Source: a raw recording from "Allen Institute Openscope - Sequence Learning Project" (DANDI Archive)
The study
Head-fixed mice on a running wheel passively watch three 2 s natural movie clips (A, B, C) while two-photon microscopy images four visual cortical areas at two depths each. Sessions in random order come before and after training in the fixed order A-B-C. The project asks whether cortical neurons come to predict a learned sequence, and whether this is common to several areas.

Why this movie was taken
It is one excerpt of many recordings, not chosen for what it shows. Awake male mouse 684475 (102 days, Cux2-CreERT2;Camk2a-tTA;Ai93) is in training with no earlier A-B-C training on record, 22 min in, repeats 216-226 of 500. The area is lateromedial visual cortex (LM), 275 µm deep. GCaMP6f in upper-layer excitatory neurons brightens when a cell fires. Left: fluorescence, fixed contrast. Right: dF/F against each pixel's median in this clip, 0% black to +30% white; flickering speckle is noise. There are 142 frames over 59.26 s (about 0.42 s apart), each averaging 4 raw frames; pixels 1.21 µm. Images are motion-corrected, cropped, shrunk and smoothed; brief events are blurred. Clips run back to back: C starts at 0.8 s, A at 2.8 s, B at 4.8 s, and so on. Running is 0 cm/s except 1-2 cm/s at about 33-42 s.

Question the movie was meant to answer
Which cells, if any, change in brightness, when, and is there any relation to the clips or to running?

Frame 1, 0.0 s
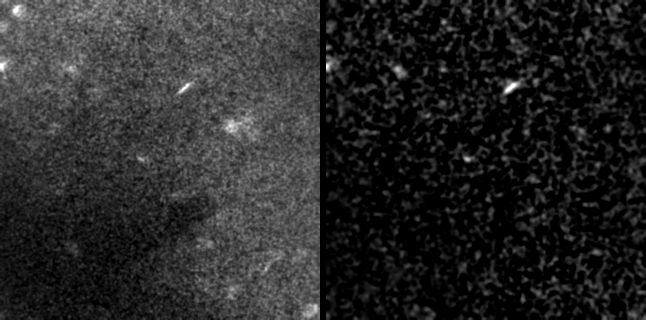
Upper-layer excitatory neurons in area LM, a higher visual area, take input from primary visual cortex and other cortical areas and pass it on. When one fires, voltage-gated calcium channels open and GCaMP6f binds the calcium that enters, brightening within tens of milliseconds and fading over several hundred. The experiment asks whether repeated A-B-C clips draw locked or predictive firing from these cells. With no earlier A-B-C training on record, anything learned here would probably have built up over the roughly 216 repeats so far.

At this moment clip B is about 1.2 s in, the mouse is still, and activity is sparse. A short, thin process above the centre is clearly above its own median, so it probably carries a calcium event in a dendrite or axon crossing the focal plane; its parent soma cannot be identified. A structure cut by the left edge, a spot near it, and a weaker one left of centre are also raised. The bright cluster right of centre barely exceeds its baseline, so its brightness probably reflects resting fluorescence or expression rather than firing now. Diffuse glow is mostly unresolved neuropil, and the dim lower-left region probably lies under a blood vessel. One frame cannot link any signal to the clip.

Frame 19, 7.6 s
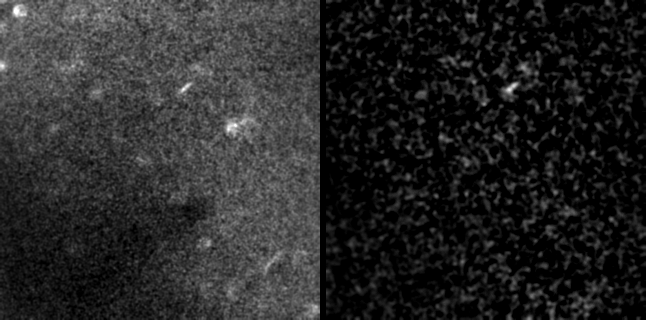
Individual neurons fire briefly and at different times while their neighbours stay quiet, as expected of sparse coding in upper layers. Two bodies left of centre fire in overlapping succession: the one nearer the centre is already strong at 0.4 s, before C starts at 0.8 s, and the other peaks at 0.8-1.3 s. C cannot have triggered the first, and neither fires in the next C. The thin process follows, rising at 1.3 s, peaking at 1.7 s about 0.9 s into C and fading by 2.5 s. It fires again, more weakly, at 7.1 s, 0.3 s into the next C. Drive from C could explain this, but the process was also raised late in B at 0.0 s, and two cycles cannot separate drive from chance or learned anticipation.

During B the upper-left corner cell flares at 5.0 s, 0.2 s after the clip begins. At 5.5 s an elongated process at the bright cluster lights by about 17%, while the round body beside it hardly changes. That separation suggests a dendrite of another neuron, or a dendritic event on its own. A left-edge cell, already raised late in A, peaks in the same frame, and a patch beside the presumed vessel stays raised until 6.3 s. The mouse is still throughout, so running cannot explain these events.

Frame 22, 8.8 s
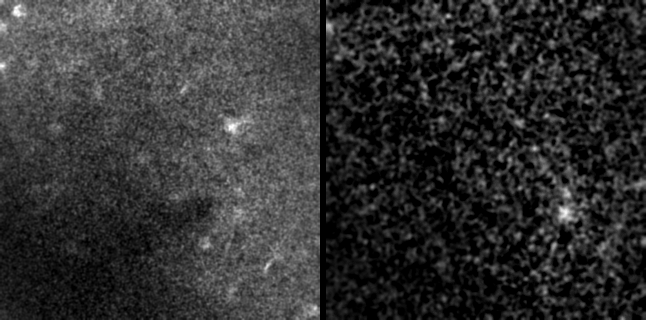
A neuron, or a cluster of processes, beside the presumed vessel probably builds up calcium late in clip C. Its patch is at baseline at 7.6 s, faintly raised at 8.0 and 8.4 s, and clearly brighter at 8.8 s. GCaMP6f rises quickly after a single burst, so this slower climb suggests repeated or increasing firing. The rise begins before A starts at 8.8 s, so A cannot have triggered it; late-C content, spontaneous firing or anticipation of A could, and one cycle cannot separate them.

At 8.8 s diffuse fluorescence also rises across much of the upper and right field, probably from many axons and dendrites active together, perhaps at the C-to-A change, although a small depth shift could contribute to this and to the patch's last step. Meanwhile the thin process fades by 8.0 s, consistent with a brief event. A structure at the upper left edge rises at 8.0 s and then weakens. The mouse remains still.

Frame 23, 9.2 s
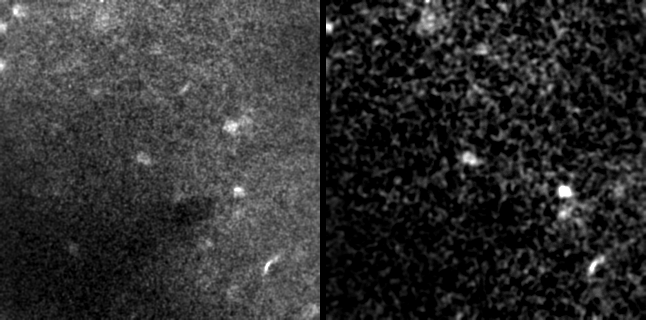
Several separate structures turn on together about 0.4 s into clip A. The strongest is a compact, roughly soma-sized body just above the patch beside the vessel, now past the 30% dF/F ceiling. It was at most faintly raised at 8.8 s, so most of its rise fits one fast calcium influx from a spike or short burst. A second body near the centre, a curved process at lower right (probably dendrite or axon) and a weaker, diffuse patch at upper left also rise. The central body also fired around the previous B-to-C change at 0.4-0.8 s, so it is not tied to A. The vessel-side patch partly fades, so its firing has probably slowed.

The broad glow of 8.8 s persists in bright tissue, about 4% above its median, but falls over the dark vessel. That fits activity in neuropil of the focal plane better than a uniform rise in stray light, although a depth shift could also sharpen the shadow.

The timing fits neurons sharing a visual response to A's opening, but one presentation cannot separate this from spontaneous co-activity or learned timing. The mouse remains still, excluding running.

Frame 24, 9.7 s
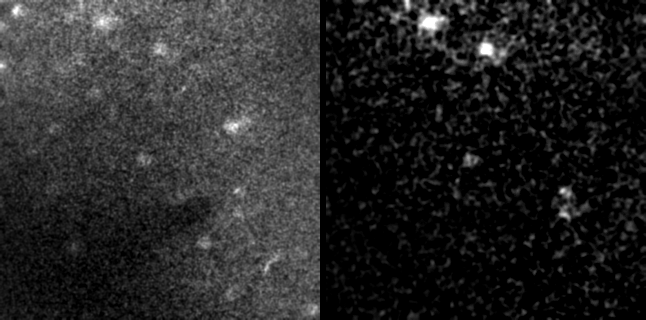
Firing passes from one small group of neurons to another about 0.9 s into clip A. The diffuse upper-left patch, already weakly raised at 9.2 s, strengthens sharply, and a compact, probably soma-sized body just to its right goes from faintly raised to past the 30% dF/F ceiling, which suggests new spikes in both since the last frame. Meanwhile the body above the vessel-side patch and the one near the centre fall well below their peaks and the curved process drops to baseline. That fits firing that stopped or slowed, with calcium pumped out and GCaMP6f releasing it; thin processes usually clear calcium fastest. The vessel-side patch stays moderately raised, so its activity probably continues at a low rate.

Different cells may be responding to different moments of A as its content changes, but a single presentation cannot separate this from spontaneous activity. A small depth shift could exaggerate the contrast. The mouse remains still.

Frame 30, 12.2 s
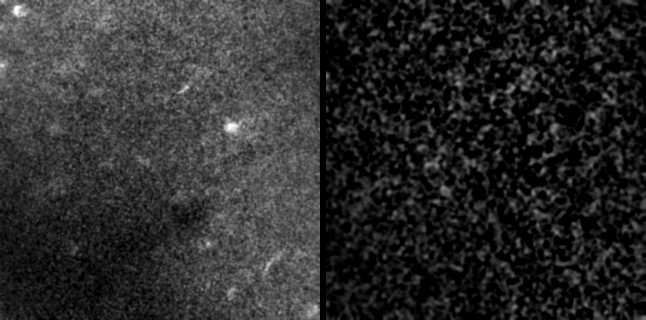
The group that fired during A goes quiet as B begins, but not all at once. The body right of the upper-left patch declines stepwise from 9.7 s and is only weakly raised by 10.9 s, so its firing probably stopped or slowed. The patch itself remains strong until 10.9 s, then falls sharply. GCaMP6f should have faded sooner after one brief burst, so spikes or synaptic input probably continued there. The vessel-side structures and central body are near baseline by 10.5 s.

The round body of the bright cluster right of centre rises modestly at 10.5 and 10.9 s, starting before B begins at 10.8 s. It is therefore probably a soma that fires weakly around A-to-B, distinct from the process beside it that lit 0.7 s into B at 5.5 s.

The thin process brightens briefly at 11.8 s, 1.0 s into B, while the curved process does not. With its raised state at 0.0 s, this weakens the idea of simple C drive. At 12.2 s only a faint, field-wide rise remains. In absolute terms it is nearly as large over the dark vessel as in bright neuropil, so local firing cannot explain most of it; stray out-of-focus light or a focus shift could. The mouse is still.

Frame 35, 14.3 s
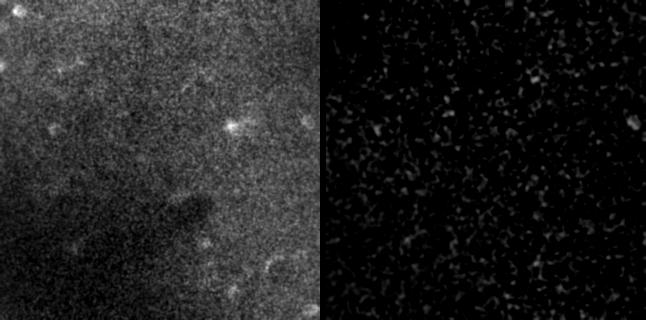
Sparse firing resumes around the B-to-C change, again in one small structure after another. A small upper-left structure, probably a soma below the corner cell, rises at 12.6 s, 1.8 s into B, and weakens through 13.4 s. C starts at 12.8 s, so it cannot have triggered this; late-B content, spontaneous firing or anticipation could.

The compact central body, probably a soma, is faintly raised at 13.0 s, peaks at 13.4 s about 0.6 s into C, weakens at 13.9 s and is at baseline by 14.3 s. That course fits a short burst followed by calcium clearance. The same body fired from just before C at 0.4 s and again early in A at 9.2 s, and was silent in the C between, so C may contribute but does not drive it alone.

The thin process does not rise clearly above its median during this C, further weakening simple C drive. At 14.3 s, a compact body near the right edge brightens weakly, 1.5 s into C. The field-wide rise subsides by 13.0 s. The mouse remains still.

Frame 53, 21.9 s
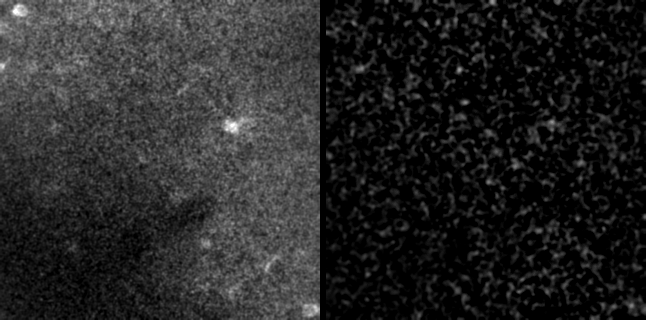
The neuron right of centre fires strongly at the A-to-B change. Its soma is faintly raised at 16.4 s, 1.6 s into A, and past the 30% dF/F ceiling at 16.8 s with several branching dendrites. In other pyramidal neurons, spikes travel back into dendrites and open calcium channels there, so this is probably a burst. A focus shift would not light one cell's branches so selectively. By 18.1 s only a trace remains. Its modest rise at 10.5-10.9 s had the same timing, so late-A content or learned anticipation of B is possible; two events do not exclude chance.

At 18.5 s, 1.7 s into B, the elongated process beside this soma lights by about 19% while the soma continues its decay. At 16.8 s the reverse held. The two therefore have separate activity: the process may be another neuron's dendrite or a local dendritic event. It lit at 5.5 s too, so its timing in B is not fixed. The upper-left soma that rose late in B at 12.6 s also rises at 18.5 s, again about 1.7 s into B.

At 16.0 s, 1.2 s into A, a body left of centre and the left-edge cell fire together. The upper-left group active in A at 9.7 s is near baseline at 15.6 and 21.9 s, arguing against a reliable response. The mouse remains still.

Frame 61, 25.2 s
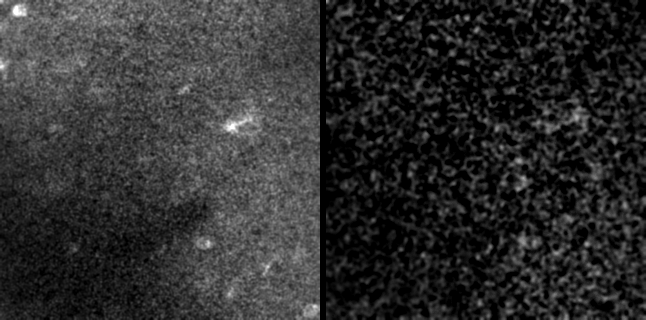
Two neurons fire in overlapping succession around the A-to-B change. A compact body just below the presumed vessel is at baseline at 22.3 s, already raised by about 30% at 22.7 s with the curved process, and strongest at 23.1 s, with a short process faintly raised beside it. B starts at 22.8 s and each frame averages about 0.4 s, so the event began within one frame of the change; late-A content, the change itself or anticipation of B could each have started it. Only a small remnant remains at 23.5 s, which fits a brief burst and quick calcium clearance. The upper-left corner cell is faintly raised at 22.7 s, saturates at 23.5 s and is at baseline by 24.8 s, so it probably kept firing after 23.1 s.

The corner cell also flared early in B at 5.0 s, so early-B drive is possible but unreliable, since no flare occurred in the two B clips between. The neuron right of centre stays near baseline through this change, weakening a fixed A-to-B response.

At 25.2 s, 0.4 s into C, a faint, broad rise accompanies sharper branches on that neuron and a ring-like outline of the lower body, probably cytoplasmic GCaMP around a nucleus. A focus shift explains this better than firing. The mouse remains still.

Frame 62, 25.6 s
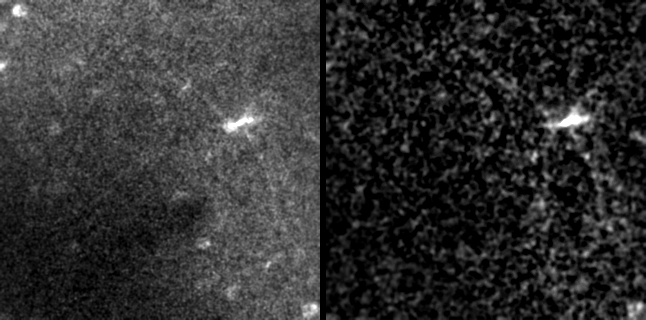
The elongated process beside the right-of-centre soma is active again, this time 0.8 s into clip C. It climbs from about 10% at 25.2 s to 27% at 25.6 s, past the display ceiling in places, while the round soma rises only about 7%. A rise this fast fits calcium entering during a spike, a short burst or a local dendritic event. The faint signal at 25.2 s was therefore probably the start of it, not only a focus shift.

The process took the same form at 5.5 and 18.5 s, when the rest of the field barely brightened, which favours real activity. The soma fired without it at 16.8 s, so the two may belong to different neurons. Activity 0.7 s into B, 1.7 s into B and now 0.8 s into C gives no fixed relation to a clip.

The broad glow of 25.2 s persists and is strongest toward the lower right, and faint streaks appear below the process. They may be its branches or neuropil. A corner structure at lower right is modestly raised, so a focus shift may exaggerate the picture. The thin process stays near its median, and the mouse is still.

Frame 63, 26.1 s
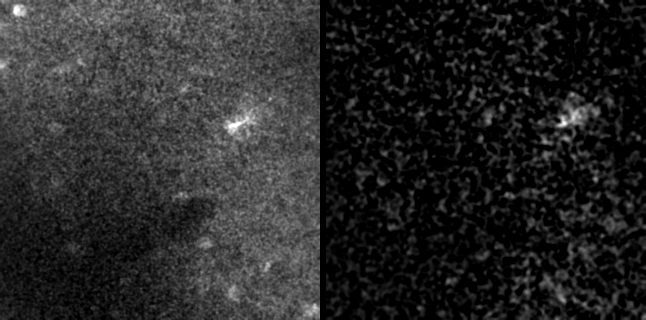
The elongated process right of centre loses about half of its calcium signal by 1.3 s into clip C, falling from 27% to 15%. Its remaining strong part lies at the end nearest the soma, with a weaker, diffuse rise above and to its right. This fits activity that has stopped or slowed, with calcium being pumped out and GCaMP6f releasing it. The diffuse remainder could be residual calcium in neighbouring branches or in cytoplasm just out of focus. The round soma stays only about 5% above its median, so it contributes little.

The resting outline of this cluster changes from a solid bar to branches, the lower-right corner structure and the left-edge spot dim, and the broad glow falls in the same step. A brief focus shift and return could contribute to all of these. It is less likely to be the whole explanation, because the process faded in a similar graded way over several frames after 18.5 s, when the field was steady. No other cell clearly turns on, and the mouse remains still.

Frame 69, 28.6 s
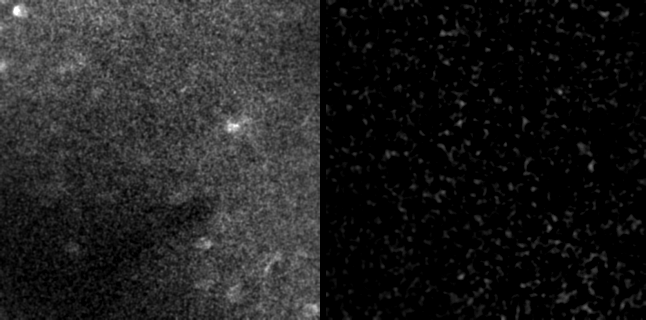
The upper-left corner cell fires again, this time around the C-to-A change. It is at baseline at 26.5 s, clearly raised at 26.9 s, past the 30% dF/F ceiling at 27.3 s, weak at 27.7 s and at baseline by 28.2 s. This fits a short burst followed by calcium clearance. A starts at 26.8 s, so the first rise is too close to the change to say that A triggered it. The same cell was active early in B at 5.0 and around 23.1-24.4 s, so specific early-B drive is less likely; irregular firing or an unreliable response to clip changes remains possible.

The elongated process beside the right-of-centre soma fades gradually, to about 7% at 26.5 s and near baseline by 27.3 s. That slow tail favours real calcium entry at 25.6 s over a focus shift alone. A diffuse patch toward the right edge is weakly raised at 26.5-26.9 s, already during C, and then fades. By 28.6 s, late in A, no cell is clearly active. The mouse remains still.

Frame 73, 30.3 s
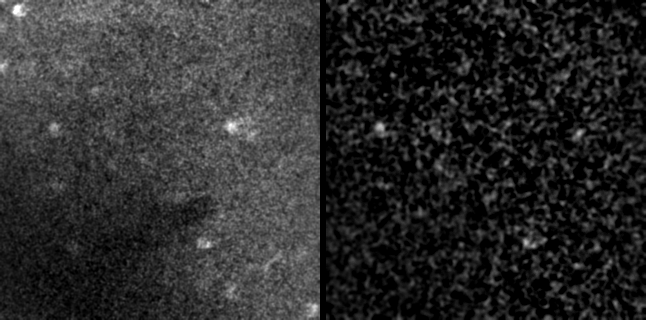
Two neurons repeat their order from the previous A-to-B change. The body just below the vessel goes from baseline at 28.6 s to past the dF/F ceiling at 29.0 s, 0.2 s into B, with short processes raised beside it. Calcium has probably spread into its proximal dendrites during a burst. It is only weakly raised by 29.4 s, when the upper-left corner cell rises; that cell is at baseline by 29.8 s.

The match to 22.7-23.5 s makes drive at the A-to-B change more plausible for the lower body. Its earlier rise began by 22.7 s, within a frame of the change, so content at the end of A, the start of B, learned anticipation or chance all remain possible. No such response occurred at the earlier A-to-B changes. The corner cell also fired around C-to-A, so it is less specific.

A third cell, toward the left, fires 1.0 s into B at 29.8 s, its ring-like outline suggesting a soma with a dim nucleus, and fades by 30.3 s. A faint, field-wide rise then accompanies weak signals at the lower body and right-of-centre neuron, so focus may contribute. The mouse remains still.

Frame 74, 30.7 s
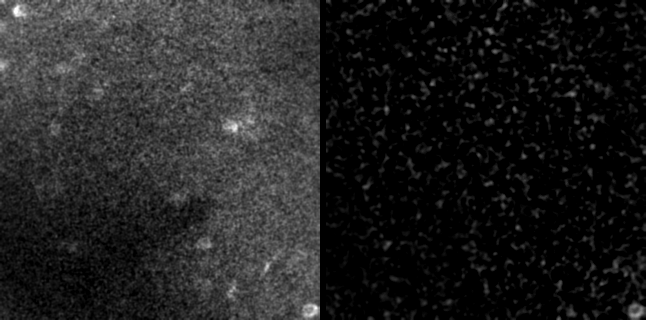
The neurons active earlier in clip B return to rest as B gives way to C. The left-hand cell and the body below the vessel, both still weakly raised at 30.3 s, are now near their medians, which fits calcium clearance after short bursts. The right-of-centre neuron also loses its faint rise. The field-wide glow falls in the same step, so either neuropil activity eased or the focal plane moved.

Only the cell in the lower-right corner stands out, as a moderately raised ring, probably GCaMP-filled cytoplasm around a dim nucleus. This suggests the corner structure noted at 25.6 s is a soma. It may have fired, but thin processes nearby sharpen and the right-of-centre neuron's branches reappear in the resting image, so a small depth shift that brings its middle into focus could explain the ring. Its timing, almost exactly at B-to-C, cannot separate late-B drive, anticipation or chance. The mouse remains still.

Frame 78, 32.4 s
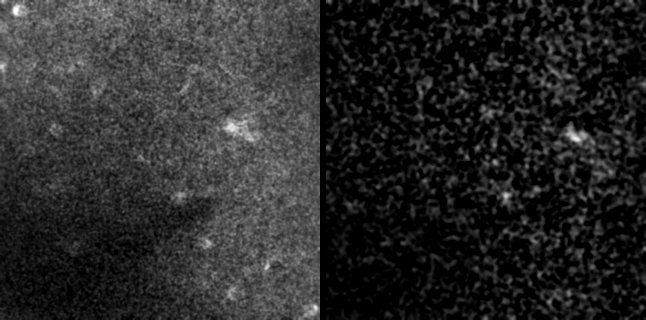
Most neurons stay quiet through the first part of clip C, and a modest rise then appears at 32.4 s, 1.6 s into it. The right-of-centre neuron goes from baseline at 31.9 s to clearly raised on one side of its bright body, and a small structure at the vessel's upper edge brightens more weakly. Both could reflect new spikes, but a faint glow rises across much of the field and the neuron's resting outline extends on the same side, so a focus shift may explain much of this. A similar glow with vessel-side activity came late in C at 8.4-8.8 s, but it was not noted in the Cs between, so reliable C drive is doubtful. Running begins around 33 s, so rising arousal or a postural movement just beforehand is also possible.

The corner cell's ring shrinks by 31.1 s and is gone by 31.5 s, fitting calcium clearance or refocusing. A nearby small body is raised weakly at 31.1 and 31.9 s but not at 31.5 s, too inconsistent to call firing.

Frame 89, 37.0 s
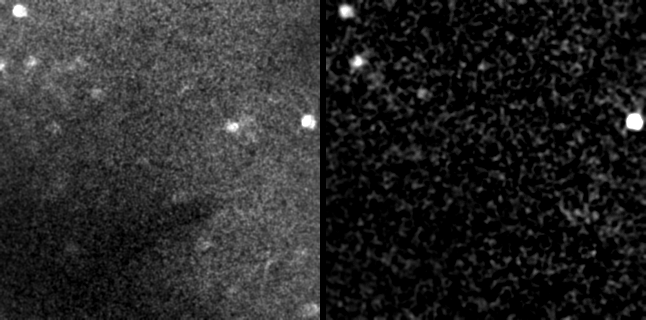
Several neurons are active around the B-to-C change, after scattered firing at the start of the slow run. A compact cell at the right edge is faintly raised at 36.1 s, about 30% above its median at 36.6 s while B still plays, and past the ceiling at 37.0 s, 0.2 s into C. The upper-left corner cell has been climbing since 35.3 s. C cannot have started either. A soma below the corner cell is faintly raised at 36.6 s and peaks at 37.0 s. It also rose 1.7-1.8 s into B at 12.6 and 18.5 s, so this is its third event at the end of B. Late-B content is therefore plausible for it, with anticipation of C or chance still open.

The body below the vessel fires at 34.9 s, 0.1 s into B, more weakly than before, and has cleared by 35.3 s. It has now risen at three successive A-to-B changes, which makes a relation to this change harder to dismiss. A body below the right-of-centre soma is raised at 34.0 s, 1.2 s into A, and fading at 34.5 s; an upper-left body rises weakly at 35.7 s.

Diffuse fluorescence is about 2% up at 33-36 s, which could be neuropil arousal or a focus shift with movement. Few somata are active then, so the slow run does not recruit the population at once.

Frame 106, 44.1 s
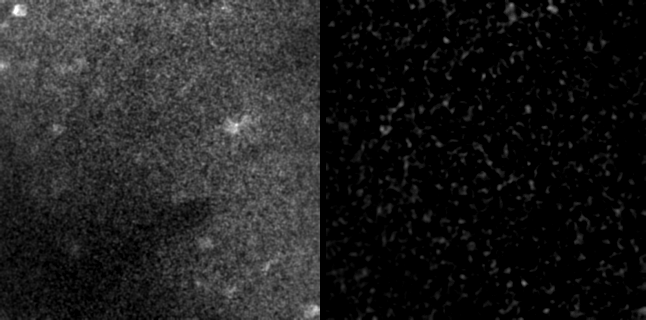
Firing passes among different neurons while the mouse runs slowly, still a few at a time. During C an upper-left body and one low in the field rise at 37.4 s, and a left-hand body fires at 37.8 s. By 38.2 s the right-edge cell has nearly cleared its calcium, while the corner cell stays high until 38.7 s. More structures are active than in the still period before the run, but no more than at 9-18 s, so the run need not be the cause.

At 39.1 s, 0.2 s into A, the compact body beside the vessel's tip is past the ceiling. It is the body that fired 0.4 s into A at 9.2 s, so A's opening may drive it, though unreliably, because it was silent in the four A clips between. A separate upper-left body, not in the 9.7 s group, peaks at 39.5 s. Both have mostly cleared by 40.3 s.

As A gives way to B at 40.8 s, the body below the vessel rises weakly, its fourth successive A-to-B change, and a neighbour below it rises more strongly. The lower-right corner cell is already strongly raised at 42.4 s, 1.5 s into B, peaks at 42.9 s as C begins and is at baseline by 44.1 s. C cannot have started this; with its ring at the end of B at 30.7 s, late-B drive is plausible, though anticipation or chance remain. At 44.1 s, after the run, no cell is clearly active.

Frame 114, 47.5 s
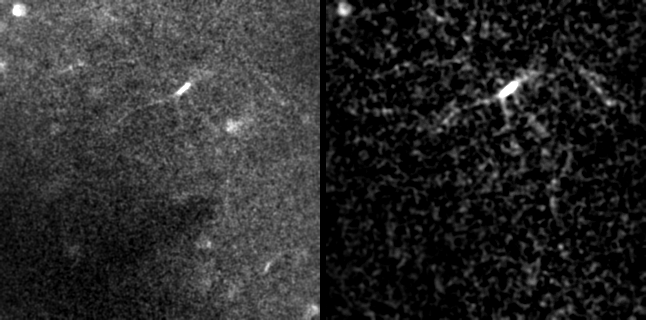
A neuron with a branching arbor above the centre fires strongly 0.7 s into clip B. At 47.1 s its main segment is near baseline; at 47.5 s it is past the 30% dF/F ceiling, with fine branches raised on both sides and below. The rise fits a burst whose spikes invade the dendrites, although a local dendritic spike is also possible. Its place and slant match the thin process, which is therefore probably this neuron's dendrite or part of its soma. Separate streaks nearer the right edge and below may be its distal dendrites or other cells.

The upper-left corner cell also rises. It has been active early in several Bs but at other clip changes too. The body below the vessel stays quiet, ending its run of four successive A-to-B changes, so any drive at this change is unreliable.

Earlier, a body just below and left of the right-of-centre soma fires briefly at 45.8 s, 1.0 s into A. It lies nearly 50 µm from the body raised 1.2 s into A at 34.0 s, so these are different structures. The right-edge cell fires at 47.1 s, 0.3 s into B, and has mostly faded by 47.5 s. The mouse is still.

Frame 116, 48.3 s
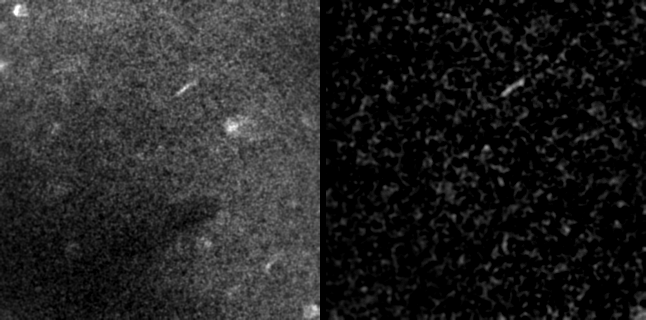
The branching neuron clears its calcium from the thin processes first, which fits a burst that has ended or slowed. Its fine branches are lost in the noise by 47.9 s, while the main segment is still past the 30% dF/F ceiling over a shorter length; by 48.3 s only a weak, thin line remains. Thin dendrites have more membrane per volume, so they usually extrude calcium faster, but their signal also started weaker and would reach the noise sooner. A slight depth shift may contribute to the slimmer outline.

The streaks toward the right edge and below vanish with the branches, which is compatible with one shared arbor but does not prove it. The upper-left corner cell is also at baseline by 47.9 s, so its event was brief.

The thin process was also raised 1.0-1.2 s into B at 0.0 and 11.8 s, making mid-B drive possible, though unreliable: no such rise was noted in most other Bs, and it also rose in C. No other cell clearly turns on, and the mouse is still.

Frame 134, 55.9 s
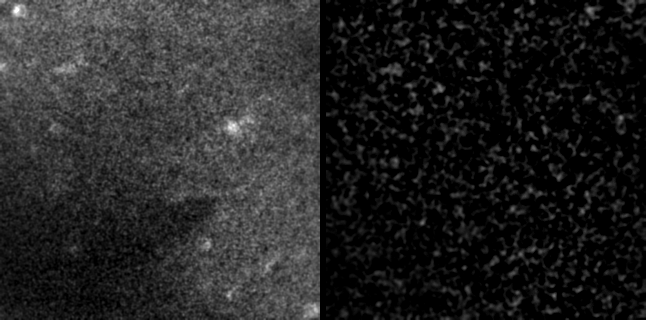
Firing returns to a sparse trickle as the branching neuron finishes clearing its calcium: its thin process is near baseline by 49.6 s, 0.8 s into C, and shows no comparable rise by 55.9 s. The strongest new event is in an upper-left body that jumps to about 25% at 55.5 s, 0.6 s into C, and is only weakly raised at 55.9 s, which fits a short burst. It also rose 0.6 s into C at 37.4 s, so weak C drive is possible; it is well away from the patch active in A at 9.7 s.

The left-edge cell near the upper-left corner is strongly raised at 52.1 s, 1.2 s into A, still weakly raised at 53.4 s and at baseline by 54.6 s. It fired at the same point of A at 16.0 s, so mid-A content may drive it sometimes; its peak in B at 5.5 s shows that it is not exclusive.

The soma below the corner cell rises weakly at 48.8 s and again at 54.6 s, each time 1.7-1.9 s into B. With 12.6, 18.5 and 36.6-37.0 s, it has now risen at the end of five of nine Bs and at no other point. That is the most consistent clip relation so far, and late-B content or anticipation of C could produce it. A body at the vessel's upper edge is weakly raised at 50.0-50.4 s, late in C, as it was at 32.4 s. The right-of-centre neuron stays near baseline, and the mouse is still.

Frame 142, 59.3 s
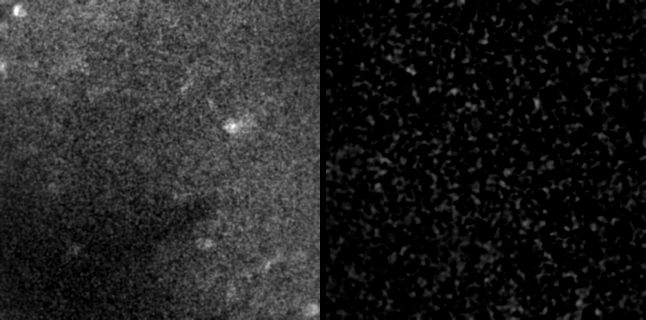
The imaged population stays almost silent, with one small event early in clip A. The body beside the vessel's tip is weakly raised at 57.2 and 57.6 s, up to 0.7 s into A, and is lost in the noise by 58.0 s, which fits a weak, brief calcium influx. It is the body that fired strongly in the first half-second of A at 9.2 and 39.1 s, so an occasional response to A's opening is plausible.

At 58.8-59.3 s, the first 0.5 s of B, neither the upper-left corner cell nor the body below the vessel rises, so any early-B or A-to-B drive in them is unreliable. The right-of-centre neuron also stays near baseline.

Over the whole clip most cells skip most cycles, but their timing is not random. Firing across the population repeats with the 6 s A-B-C cycle far more than when cycles are shifted at random, and not at nearby periods. The clearest cases are the upper-left soma at the end of B (five of nine cycles) and the body below the vessel at A-to-B (four in a row). In a fixed order, visual drive and learned anticipation share that timing, so this clip alone cannot separate them. Active structures were about twice as frequent during the slow run as in the rest, but one still stretch was as active, so no running effect can be claimed.

